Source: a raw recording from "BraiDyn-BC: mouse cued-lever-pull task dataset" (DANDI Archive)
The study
25 water-restricted, head-fixed mice were imaged over 15 sessions while learning to pull a lever with the right forelimb within 1 s of a tone and hold it for a water drop. The collection links cortex-wide activity to movement and to behavioural change.

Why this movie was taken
It is one recording of many, not chosen for what it shows. Awake female VGluT1-Cre::Ai162 mouse VG1-GC#53, training day 10 (61 of 69 trials rewarded). Wide-field GCaMP6s in excitatory neurons, through intact skull: population calcium, not single cells. Olfactory bulbs top, visual cortex bottom, left hemisphere left. Left panel: blue-excited fluorescence, fixed contrast. Right: blue minus violet dF/F against each pixel's 25th percentile in the clip, -4.9% (black) to +26.0% (white); some blood-flow signal remains on vessels. 199 frames, 0 to 59.4 s, about 0.3 s each (9 raw frames averaged), so faster changes are blurred. No scale. Tones with successful pulls: 3.9, 29.8, 58.7 s; water: 4.4, 30.2, 59.3 s. Other pulls start at about 10.7, 16.7, 21.4, 24.8, 37.1, 42.4, 47.4 and 52.4 s, mostly with licking. Motion-corrected by the authors; no bleaching correction by the movie makers.

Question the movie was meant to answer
How, if at all, does activity across dorsal cortex vary with tones, lever pulls, licking and water, and where?

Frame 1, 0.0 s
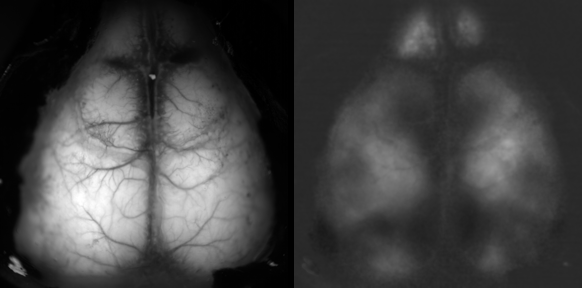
Excitatory neurons across the mouse's dorsal cortex are being read out together: VGluT1-Cre directs GCaMP6s to glutamatergic cells, and the sensor brightens when spiking and synaptic input raise their calcium. Frontal motor areas, the somatosensory body map, midline retrosplenial cortex and visual cortex lie behind the olfactory bulbs, linked by long-range and callosal axons. In other work, right forelimb movement engages left forelimb motor and sensory cortex, while licking and arousal recruit both hemispheres widely. The movie asks how tone, pull, lick and water activate this network in a practised animal.

No tone has sounded, yet the cortex is not uniformly quiet. Central, probably limb and trunk, somatosensory cortex is the most active region on both sides, reaching roughly 10% above its low-activity reference on the left and 14% on the right, while medial frontal and retrosplenial cortex sit near theirs. Smaller paired patches are active in posterior visual cortex. The olfactory bulbs are also raised, the left more (about 10% against 6%), perhaps from odour- or sniff-driven input to mitral and tufted cells. The near-mirror pattern fits shared callosal or thalamic drive, such as spontaneous activity or unscored body movement. A single frame cannot separate these, or show whether the signal is rising or decaying.

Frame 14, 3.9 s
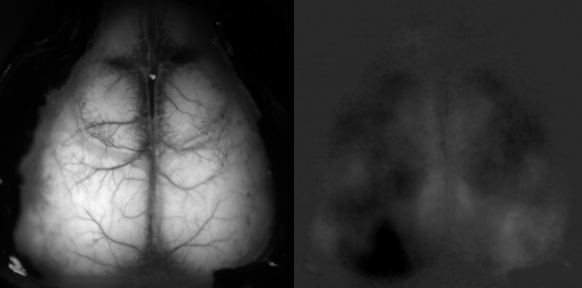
The opening activity was on its way down: excitatory neurons in limb and trunk somatosensory cortex lose most of their calcium signal within about 1.2 s and are near or below reference by 1.8 s. That speed fits GCaMP6s clearing after a spontaneous or movement-linked burst. The olfactory bulbs behave differently, first rising to about 13% on the left at 0.9 s and then fading by about 3 s, so they probably have a separate drive, perhaps sniffing.

Activity then moves to the midline. At 2.7 to 3.0 s retrosplenial and medial frontal cortex rise together on both sides, retrosplenial to about 8%, while lateral somatosensory cortex stays low. This pulse is gone by 3.6 s and a weaker one is forming at 3.9 s. These areas are strongly interconnected in other work, so a shared internal state, possibly waiting, could recruit them.

Visual cortex falls on both sides by 2.1 s, deepest on the right. The right recovers and rises above reference by 3.9 s, while the left sinks to the display floor from 3.3 s, suggesting reduced excitatory drive there, though residual blood signal may contribute. These changes begin before the tone, and at its onset no clear forelimb-motor response has appeared.

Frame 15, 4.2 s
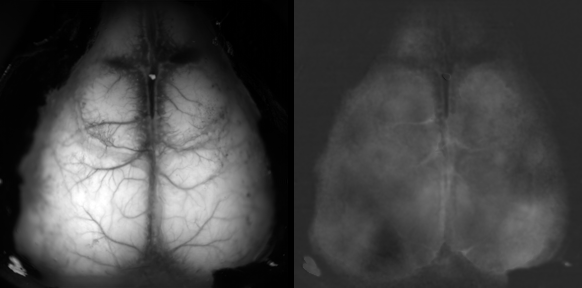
Excitatory neurons across both hemispheres appear to become active together as the mouse makes its rewarded pull and starts to lick, around the arrival of water. Within one 0.3 s step, frontal motor, limb and trunk somatosensory, and retrosplenial cortex go from near or below reference to several percent above it, and the left olfactory bulb rises too. The speed and breadth fit a widely shared drive, probably arousal plus movement-related input. In other work, movement and arousal recruit much of dorsal cortex (PMC11136495). The left forelimb areas do not clearly stand out from their right-sided partners, so no contralateral pull signal can be isolated yet.

The earlier pattern persists beneath this rise: right lateral visual cortex remains among the most active areas, and the left visual patch is still low but much shallower.

Part of the rise may not be neuronal. The large midline veins light up along their whole width, probably because their blood content changes quickly with movement. In other work, large draining veins lose haemoglobin at locomotion onset (PMC11931294). Sideways tissue shift is too small to explain it, so residual blood signal is the likelier contaminant of the diffuse rise.

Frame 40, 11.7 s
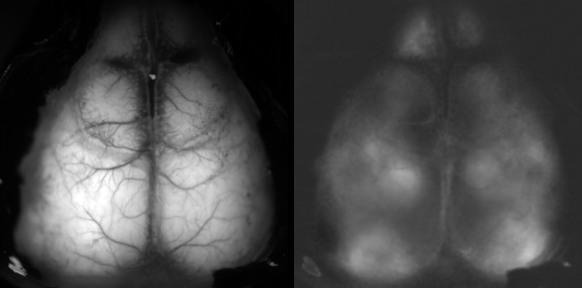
Each pull is followed by a burst in limb and trunk somatosensory cortex on both sides. After the rewarded pull, these excitatory neurons reach about 10% by 4.8 s and peak near 15 to 17% at 6.3 to 6.6 s, when licking has stopped but the lever is being deflected again, then fade to a few percent by 9.0 s. Limb and postural feedback therefore fits the late peak better than drinking. Medial frontal cortex and a lateral patch, probably whisker cortex, stay low at 5.4 s, so the broad rise at 4.2 s has become regionally selective. Anterolateral, probably orofacial, cortex outlasts the burst, more on the left, with no licks recorded after 5.8 s; chewing, swallowing or whisking could sustain it.

The olfactory bulbs reach about 10% only near 7.8 s, two seconds after licking ends, probably through sniffing.

Visual cortex then bursts on both sides, climbing from 9.3 s to about 14% (left) and 18% (right) by 10.2 s, with retrosplenial and medial frontal cortex joining. This precedes the 10.7 s pull, so that pull's feedback cannot start it. After pull onset somatosensory cortex is active again without tone or reward, so neither is required. It is now stronger on the left, consistent with right-forelimb input, but the first burst was nearly symmetric.

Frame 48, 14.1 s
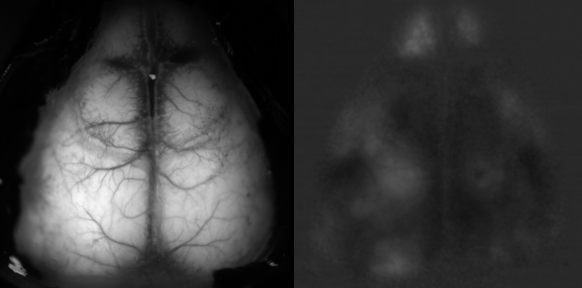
Excitatory neurons in limb and trunk somatosensory cortex sustain a second post-pull response without tone or water, while the lever stays pulled to 12.3 s and is deflected again near 13 s. The probable hindlimb area peaks at 12.3 s, near 19% on the left and 15% on the right, and the signal extends anterolaterally on both sides toward forelimb representations by 12.6 s. The left stays ahead throughout, which fits right-forelimb drive, but the strong right response means that callosal input or bilateral postural movement probably spreads it.

Visual cortex is already falling as somatosensory cortex peaks, so the two are not following one common signal. Between 12.9 and 13.8 s most of the cortex drops together, fitting loss of a shared movement or arousal drive plus GCaMP6s decay. Lateral, probably whisker, cortex dips below reference on both sides, while left limb cortex outlasts the right. The olfactory bulbs peak at 13.2 s, a second after the last lick, and have lost half of that by 14.1 s, so resumed sniffing fits better than licking. A left posterior visual patch stays raised, so it probably has its own drive.

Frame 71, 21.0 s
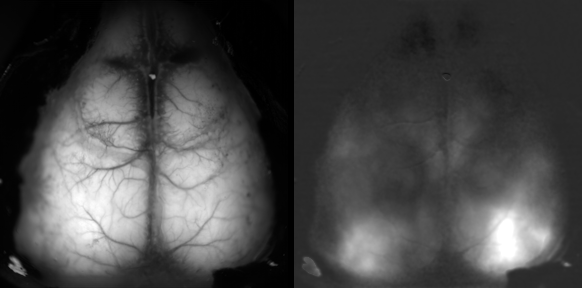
Excitatory neurons in visual cortex end this interval in their strongest burst so far, on both sides but larger on the right, where the signal reaches the 26% display ceiling and spreads laterally, probably into higher visual areas. A small right patch grows from 19.8 s, then both hemispheres ignite in one 0.3 s step at 21.0 s. As at 10.2 s, this comes before a pull (21.4 s), so pull feedback cannot cause it. Spontaneous activity, an unrecorded visual input or an eye movement could; in other work, saccades drive mouse visual cortex even with the retina silenced (PMC9534749). Slight tissue shift outlines vessels but cannot explain so broad a rise.

The 16.7 s pull repeats the earlier sequence: medial frontal and retrosplenial cortex rise modestly from 15.3 s, then bilateral somatosensory cortex activates by 16.8 to 17.1 s. It remains strong at 18.6 s, a second after pulling and licking end and as midline areas fall, and largely fades by 19.8 s, with the left outlasting the right. This supports a preparatory or waiting state followed by movement feedback.

The olfactory bulbs are low before both pulls and peak at 18.6 s, about a second after the last lick, again suggesting resumed sniffing.

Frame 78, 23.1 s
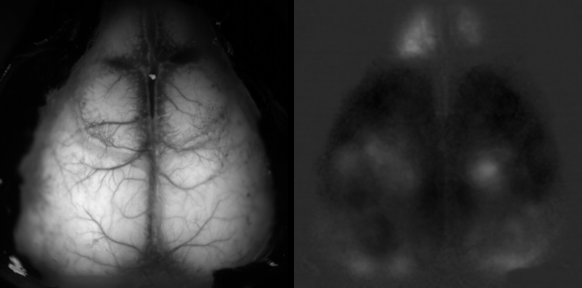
Excitatory neurons pass through a fast cortex-wide activation at the 21.4 s pull, followed by a selective somatosensory phase. In one step, frontal motor and retrosplenial cortex rise on both sides, to roughly 10 to 15%, while limb and trunk somatosensory cortex lags as a paired low zone that mostly fills in by 21.6 s. Motor command plus arousal probably drives the first phase and limb feedback the second, although averaging blurs whether the rise precedes the pull. Its abruptness suggests that a slow waiting state is not always needed beforehand.

The visual burst is meanwhile fading. By 22.2 s midline areas fall and limb cortex stands out: a broad patch on the left and a compact, longer-lasting one on the right, probably hindlimb. Right-forelimb input alone cannot readily explain that right patch; bracing by the left hindlimb might.

The olfactory bulbs surge only after the cortical surge and after licking stops at 22.0 s, so resumed sniffing fits better than licking. By 23.1 s frontal and medial cortex lie below reference, through reduced activity and perhaps residual blood signal.

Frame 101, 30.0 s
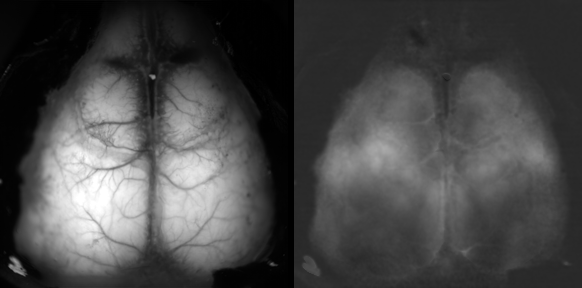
Excitatory neurons swing from their deepest cortex-wide low so far into a broad activation around the second rewarded pull. At 28.8 s, before the tone, frontal and somatosensory cortex sit at or below the display floor on both sides, while midline and posterior visual cortex stay near reference. The mouse is probably still, with movement-linked drive withdrawn, though residual blood signal may deepen the low. Retrosplenial cortex then leads, reaching about 6% on both sides by 29.4 s while limb cortex is still below reference. This precedes both the scored pull (29.7 s) and the tone (29.8 s), so preparation or rising arousal fits better than a response to either. By 30.0 s both hemispheres are raised. Left limb cortex leads at roughly 14%, with a smaller far-lateral focus on the right. Unlike at 4.2 s, this favours right-forelimb drive plus a shared arousal signal. Vessels brighten again, so residual blood signal may add to the rise.

The 24.8 s pull was briefer in its effect: bilateral frontal and somatosensory activity at 25.5 s is gone by 26.4 s. Only the olfactory bulbs outlast it, and they are low again before the tone. Medial frontal and retrosplenial cortex recover modestly near 27.3 s while visual cortex dips, then weaken by 28.8 s, so a steadily building waiting signal is unlikely.

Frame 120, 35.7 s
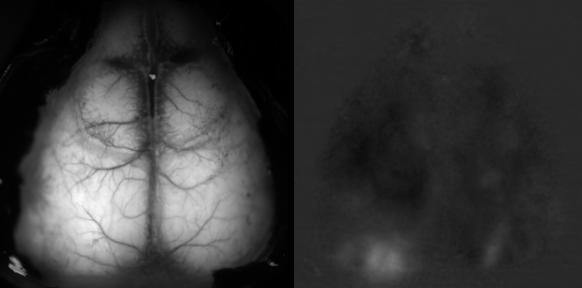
After the water drop at 30.2 s, excitatory neurons hold a longer sensorimotor response than after the unrewarded 24.8 s pull, but the lever also stays pulled to 33.2 s and licking lasts to 32.8 s, so reward, drinking and movement overlap. At 30.9 s anterolateral frontal cortex, strongest on the right, is active alongside left limb cortex and a compact right patch, probably hindlimb, while medial frontal cortex stays lower. The frontal part probably reflects licking, as in other work. It weakens by 31.8 s, but limb cortex surges again on both sides at 32.4 to 33.0 s, to 17 to 20%, spreading toward the right forelimb area. This coincides with the strongest body movement recorded in the clip, so the continuing pull and postural movement probably drive it. The late peak after the first reward also came with renewed lever movement.

The olfactory bulbs stay near 4% through the licking, then surge to about 10% at 33.9 s once it stops, and outlast the cortical collapse between 33.9 and 34.8 s.

Visual cortex drops to the display floor on both sides at 34.8 s, then left posterior visual cortex activates within 0.9 s, with a weaker right strip, while limb cortex goes silent. This independent rebound, perhaps eye-movement-linked or spontaneous, is too fast for blood flow alone.

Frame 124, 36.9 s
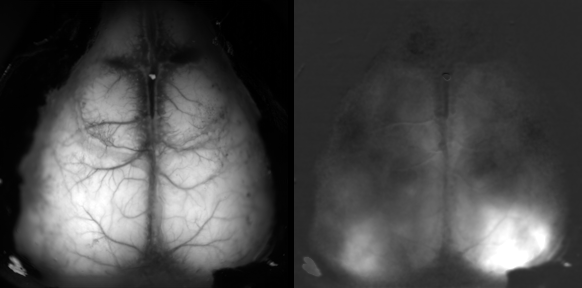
Excitatory neurons in visual cortex fire another large burst just before a pull (37.1 s), as they did before the 10.7 and 21.4 s pulls, and again much stronger on the right. The weak right strip I described at 35.7 s proves to be its beginning: by 36.0 s it is joined by a separate lateral focus, and the two merge by 36.3 s, probably primary and higher lateral visual areas recruiting each other. The signal reaches the display ceiling at 36.6 s and starts to recede by 36.9 s. Left visual activity, which led, strengthens less and shifts laterally.

Retrosplenial and medial frontal cortex rise on both sides from 36.3 s, while limb cortex stays low and only partly fills in by 36.9 s. Lateral, possibly whisker or auditory, cortex activates briefly at 36.0 to 36.3 s. Pull feedback cannot start this sequence. An orienting or eye movement before pulling could, and a slight tissue shift from 36.3 s hints at earlier body motion, but spontaneous activity remains possible. The olfactory bulbs stay low, as before other pulls.

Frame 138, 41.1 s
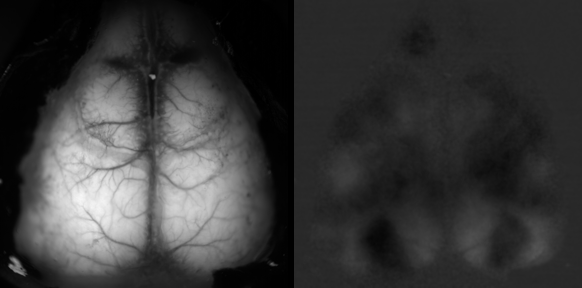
Excitatory neurons run through the now familiar post-pull sequence, then visual cortex bursts again. At 37.5 s, just after pull onset, both hemispheres are broadly active, left limb cortex leads slightly, and right visual cortex is still near the ceiling. By 38.4 s visual activity has collapsed and paired limb patches stand out, with a compact right focus, probably hindlimb. This again fits bilateral postural feedback rather than right-forelimb input alone. The olfactory bulbs peak only around 39.0 s, after licking ends at 38.3 s, supporting resumed sniffing. Anterolateral, probably orofacial, cortex lingers on the left to about 40.2 s, too long after the last lick for licking alone.

Small lateral visual foci at 39.6 s expand into a mirror-image burst by 40.5 s, reaching about 21% on the left and 26% on the right, that is gone by 41.1 s, over a second before the 42.4 s pull. That weakens my link between visual bursts and imminent pulling; eye movements or spontaneous activity fit better. Central, probably primary, visual cortex then falls below reference while its borders stay slightly raised. So steep a fall suggests residual blood signal adds to lost excitation.

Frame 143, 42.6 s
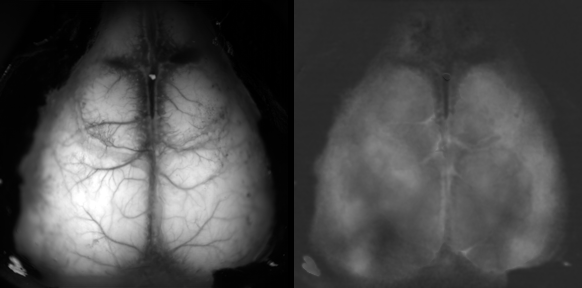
Excitatory neurons pass from a paired low into another cortex-wide activation at the 42.4 s pull, and this time the order of recruitment is clear. By 41.7 s lateral somatosensory and central visual cortex sit at or near the display floor on both sides. Retrosplenial cortex then rises along the midline, distinctly by 42.0 s, with weaker medial and anterolateral frontal activity, while lateral cortex stays low. Because this begins before the pull and before vessels brighten, neither pull feedback nor the vascular signal that comes with movement readily explains it; motor preparation or rising arousal probably does.

By 42.3 s the rise has spread across both hemispheres, though averaging may blend in pull onset. At 42.6 s left limb cortex stands out over its right partner, consistent with right-forelimb drive, but bilateral lateral bands, possibly whisker or orofacial, suggest wider body or face movement. Vessels now brighten, so residual blood signal may add to the diffuse rise. Left central visual cortex lags, while small lateral visual foci reactivate on both sides. The olfactory bulbs begin to recover only at 42.6 s, again following the cortex.

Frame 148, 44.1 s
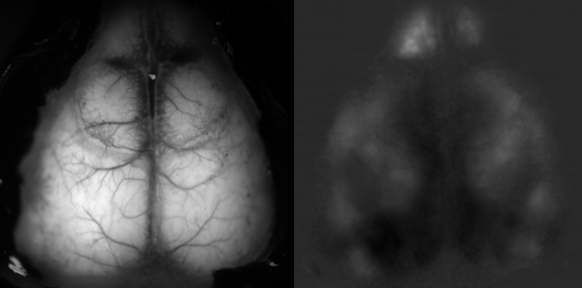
Excitatory neurons narrow from the cortex-wide activation at the pull to a bilateral limb response, then most of the cortex shuts down. Left limb cortex leads, but a compact right patch, probably hindlimb, emerges at 42.9 s and nearly matches it by 43.2 s. By 43.5 to 43.8 s the right-sided activity extends anterolaterally toward the forelimb area. This left-then-right order fits right-forelimb drive followed by bracing or callosal spread. The patches outlast the vessel brightening, so neither motion nor blood signal alone can explain them.

Retrosplenial and medial frontal cortex, recruited first, also fall first, from 43.2 s, as expected if preparation or arousal drive ends while limb feedback continues. Right dorsal frontal cortex outlasts the left, while the anterolateral, probably orofacial, margin stays active on both sides at 44.1 s, a second after the last lick, so it need not reflect licking itself. Small lateral visual foci peak near 43.2 s while left central visual cortex stays low, so these areas need not activate together.

The olfactory bulbs climb once licking ends at 43.1 s and stay high at 44.1 s, when midline and central visual cortex drop below reference; residual blood signal may deepen that low.

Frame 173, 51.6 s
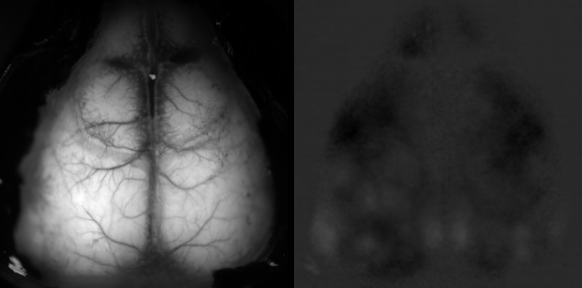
Excitatory neurons complete another full cycle around the 47.4 s pull, ending in the low state that has preceded most pulls. Limb cortex falls below reference on both sides by 45.3 s, while the anterolateral, probably orofacial, strip stays active bilaterally two seconds after the last lick, so face movement other than licking, or slow decay, is likelier. At 45.6 to 46.5 s retrosplenial and parts of visual cortex are slightly raised with limb cortex still silent, but this has faded to near reference by 47.1 s. It is therefore only weak evidence for preparation before this pull.

By 48.0 s both hemispheres are active, though bright vessels show that blood signal probably adds to this rise. At 49.2 s compact, nearly symmetric patches remain, probably hindlimb, favouring bilateral bracing over right-forelimb input alone. They fade by 50.4 s, the right slightly later, while left lateral, probably whisker, cortex drops.

The olfactory bulbs repeat their lagged rise, high at 49.2 s, a second after licking ends. By 51.6 s they and anterolateral cortex are below reference; only faint paired posterior retrosplenial patches and small visual foci, mainly left, are raised.

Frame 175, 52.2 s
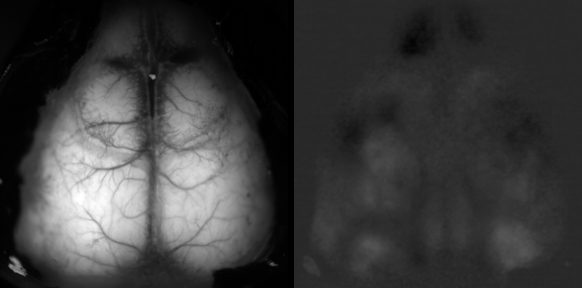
Excitatory neurons in left limb somatosensory cortex start to activate before the 52.4 s pull. By 51.9 s this area has risen a few percent, reaching back toward probable trunk or parietal cortex, while its right partner is much weaker. Medial frontal cortex rises slightly on both sides. Vessels are not outlined, so image motion is unlikely to cause this. The side fits right-forelimb preparation, or a small paw movement before the scored pull; averaging could admit pull onset only at 52.2 s.

This differs from 42.0 s, when retrosplenial cortex led and lateral cortex stayed low. Here the posterior retrosplenial patches only blur forward, so pre-pull recruitment has no fixed order.

Visual cortex reactivates on both sides, more on the right, well below its earlier bursts. Far anterolateral cortex begins recovering from its low, whereas the olfactory bulbs fall further, again dissociated from the cortical rise before a pull.

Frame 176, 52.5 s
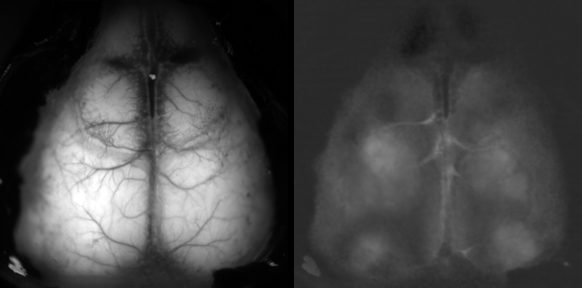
Excitatory neurons across both hemispheres enter another broad activation as the 52.4 s pull begins, and left limb cortex, already rising beforehand, remains the strongest site. It climbs within one 0.3 s step to roughly 9 to 10%, while its right partner, only faint before, now forms a clear but weaker patch. This continuity fits right-forelimb drive beginning in the left hemisphere, then callosal spread or bilateral bracing, with a shared arousal signal raising the rest. The anterolateral lows fill in on both sides, possibly as face or licking circuits join.

Visual cortex gains little beyond the general rise, so its earlier activation is not simply scaled up by the pull. Tissue between limb and visual cortex rises least.

The midline vessels brighten sharply with the pull while the brain barely shifts, so residual blood signal, more than sideways motion, may inflate the diffuse rise; the limb patches are too broad to be vessels. The olfactory bulbs remain below reference, again lagging the cortex.

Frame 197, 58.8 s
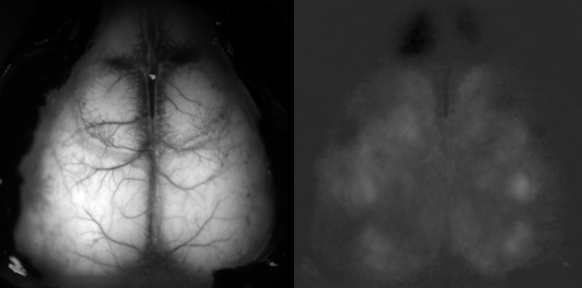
Excitatory neurons answer the unrewarded 52.4 s pull with a strong, bilateral burst, then settle before the third tone. By 53.4 s frontal cortex is broadly active, more on the right, with far-lateral foci on both sides, the right stronger, probably orofacial or secondary somatosensory. Vessels are bright then, but by 54.6 s they are not, and both somatosensory cortices remain strong, so neither blood signal nor motion can account for the response. Licking had stopped at 53.4 s, while brief lever movements at 53.8 and 54.3 s prolong the limb input, so limb and postural feedback probably sustains it. Water is not needed for a response this large and long.

The olfactory bulbs again lag, peaking at 54.6 s, about a second after the last lick, and low by 57.6 s. Posterior visual borders activate on both sides at 55.8 s as limb cortex fades.

At 58.8 s, just after the tone, frontal and retrosplenial cortex are modestly raised before vessels brighten. Averaging probably includes pull onset at 58.9 s, so preparation, arousal, tone and early pull cannot be separated. A compact right patch, probably whisker cortex, with a weaker left partner, was already visible from 55.8 s and waned near 58.0 s, so the tone did not first create it, though it is now sharper.

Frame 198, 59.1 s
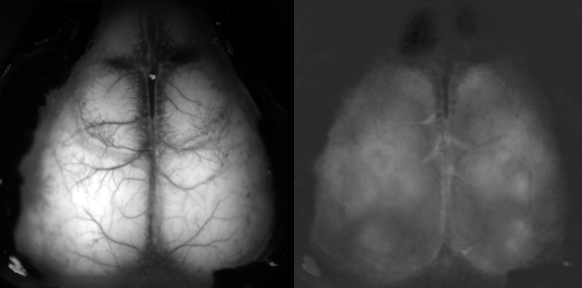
Excitatory neurons on both sides enter a broad activation between the third tone and about the time of water, as the mouse makes its rewarded pull. Limb and trunk somatosensory cortex rises most, from a few percent to roughly 8 to 10% in one 0.3 s step, with frontal motor cortex rising more modestly. The two limb areas are nearly symmetric, so right-forelimb drive is not isolated here; a shared movement or arousal drive with bilateral bracing fits better. Unrewarded pulls opened similarly, so reward is not needed, and a tone response cannot be separated from the pull.

The compact right patch, probably whisker cortex, gains little and is partly engulfed by its neighbours, and the paired visual patches also change little. The pull therefore adds to sensorimotor cortex without scaling up what was already active.

The midline vessels brighten sharply, probably as blood content changes with movement, which may inflate the diffuse rise but not the broad limb patches. The olfactory bulbs remain below reference, lagging again.

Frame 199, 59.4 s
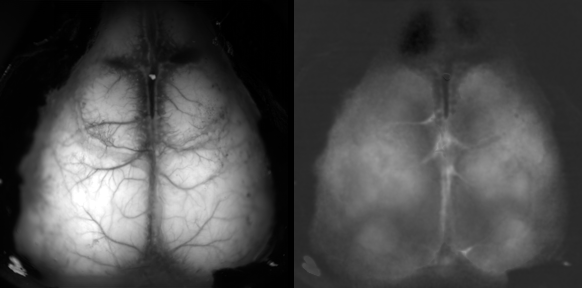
Excitatory neurons in limb and trunk somatosensory cortex hold the pull-evoked activation on both sides and gain only slightly, as the rise narrows from broad to regional. The left is now a little stronger and more extensive, consistent with right-forelimb input, but the right is close behind. Anterolateral, probably orofacial, cortex brightens on both sides just after the first licks at 59.0 s, consistent with licking. Medial retrosplenial and parietal tissue stays level or slips, as after earlier pulls, when midline areas fell before limb cortex.

The compact right patch, probably whisker cortex, holds its level and becomes hard to tell from its rising neighbours, so it probably has its own drive rather than a share of the pull signal. The right visual patch becomes more diffuse, without a burst.

Midline vessels brighten further, so residual blood signal is growing and small diffuse gains are uncertain. The olfactory bulbs remain below reference. Water arrives at about 59.3 s, and the clip ends too soon to show a calcium response to it.

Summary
Excitatory neurons across the mouse's dorsal cortex form a linked network, and their summed calcium followed a recurring cycle around lever pulls. Between pulls, frontal and somatosensory cortex often fell near or below reference (28.8, 41.7 s). Retrosplenial cortex, with weaker medial frontal activity, was raised before about half the pulls (10.2, 16.2, 29.4, 36.3, 42.0 s), but left limb cortex led at 51.9 s, so preparation had no fixed order. At the pull, both hemispheres activated within about 0.3 s (4.2, 21.3, 42.3, 52.5, 59.1 s), probably from motor drive plus arousal, with residual blood signal probably adding to some rises. Activity then narrowed to limb and trunk somatosensory cortex on both sides, usually for 1 to 3 s and longer when the lever was held or moved again, probably through movement feedback, while midline areas fell. Anterolateral cortex sometimes outlasted both this and licking. Visual cortex followed a different schedule, bursting near 10.5, 21.0, 36.6 and 40.5 s. The olfactory bulbs usually surged only after licking stopped. The clip ends at 59.4 s in the early pull response.

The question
The movie answers partly. Pulls are clearly followed by widespread activation, then bilateral limb and trunk somatosensory activity (11.7–12.6, 16.8–18.6, 42.3–43.8, 52.5–54.6 s). Limb activity rises and falls with recorded body movement (r about 0.85 over 2 s bins), whereas visual activity follows it only weakly (0.3 to 0.4). A left bias, expected for the right forelimb, appears at 11.1–12.6, 30.0, 42.6 and 51.9–52.5 s, but the right is also strongly recruited and often catches up. Unrewarded pulls gave similar responses, so neither tone nor water is required. Tone effects cannot be separated from the pull: only three tones occur, all within about 0.2 s of a pull. Late activity at 6.6 and 33.0 s coincides with continued lever and body movement, and the strong unrewarded response at 54.6 s argues against a reward-specific signal. Licking effects in anterolateral cortex remain inferred. Midline vessels brighten with many pulls although the tissue hardly shifts, so blood signal, more than sideways motion, limits small differences.

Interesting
1. Visual cortex bursts largely independently of limb cortex. Three bursts began before pulls (10.2, 21.0, 36.6 s) and a fourth ended over a second before one (40.5 s); all were larger on the right. Eye movements, uneven visual input or spontaneous activity could drive them; in other work, saccades activate mouse visual cortex even without retinal input (PMC9534749). The bursts are clear, their cause is not. Pupil and eye tracking, and recording in darkness, would test this.

2. Olfactory bulb signal is low before most pulls and peaks about 0.7 to 1.9 s after the last lick of all ten completed bouts (for example 33.9, 39.0, 54.6 s). During the long bout at 29.9–32.8 s it stayed near 4% until licking stopped. Resumed sniffing could explain this better than licking. The lag is fairly certain here, but in this mouse a day earlier one long bout peaked during licking. Respiration recording and a GFP-only control would help.

3. A compact right patch, probably hindlimb cortex, follows several right-forelimb pulls (22.2, 38.4, 42.9–43.2 s). Bracing by the left hindlimb or callosal spread could explain it. Its recurrence is moderately certain, its identity less so. Hindlimb stimulation mapping, paw video and silencing left limb cortex would separate these.

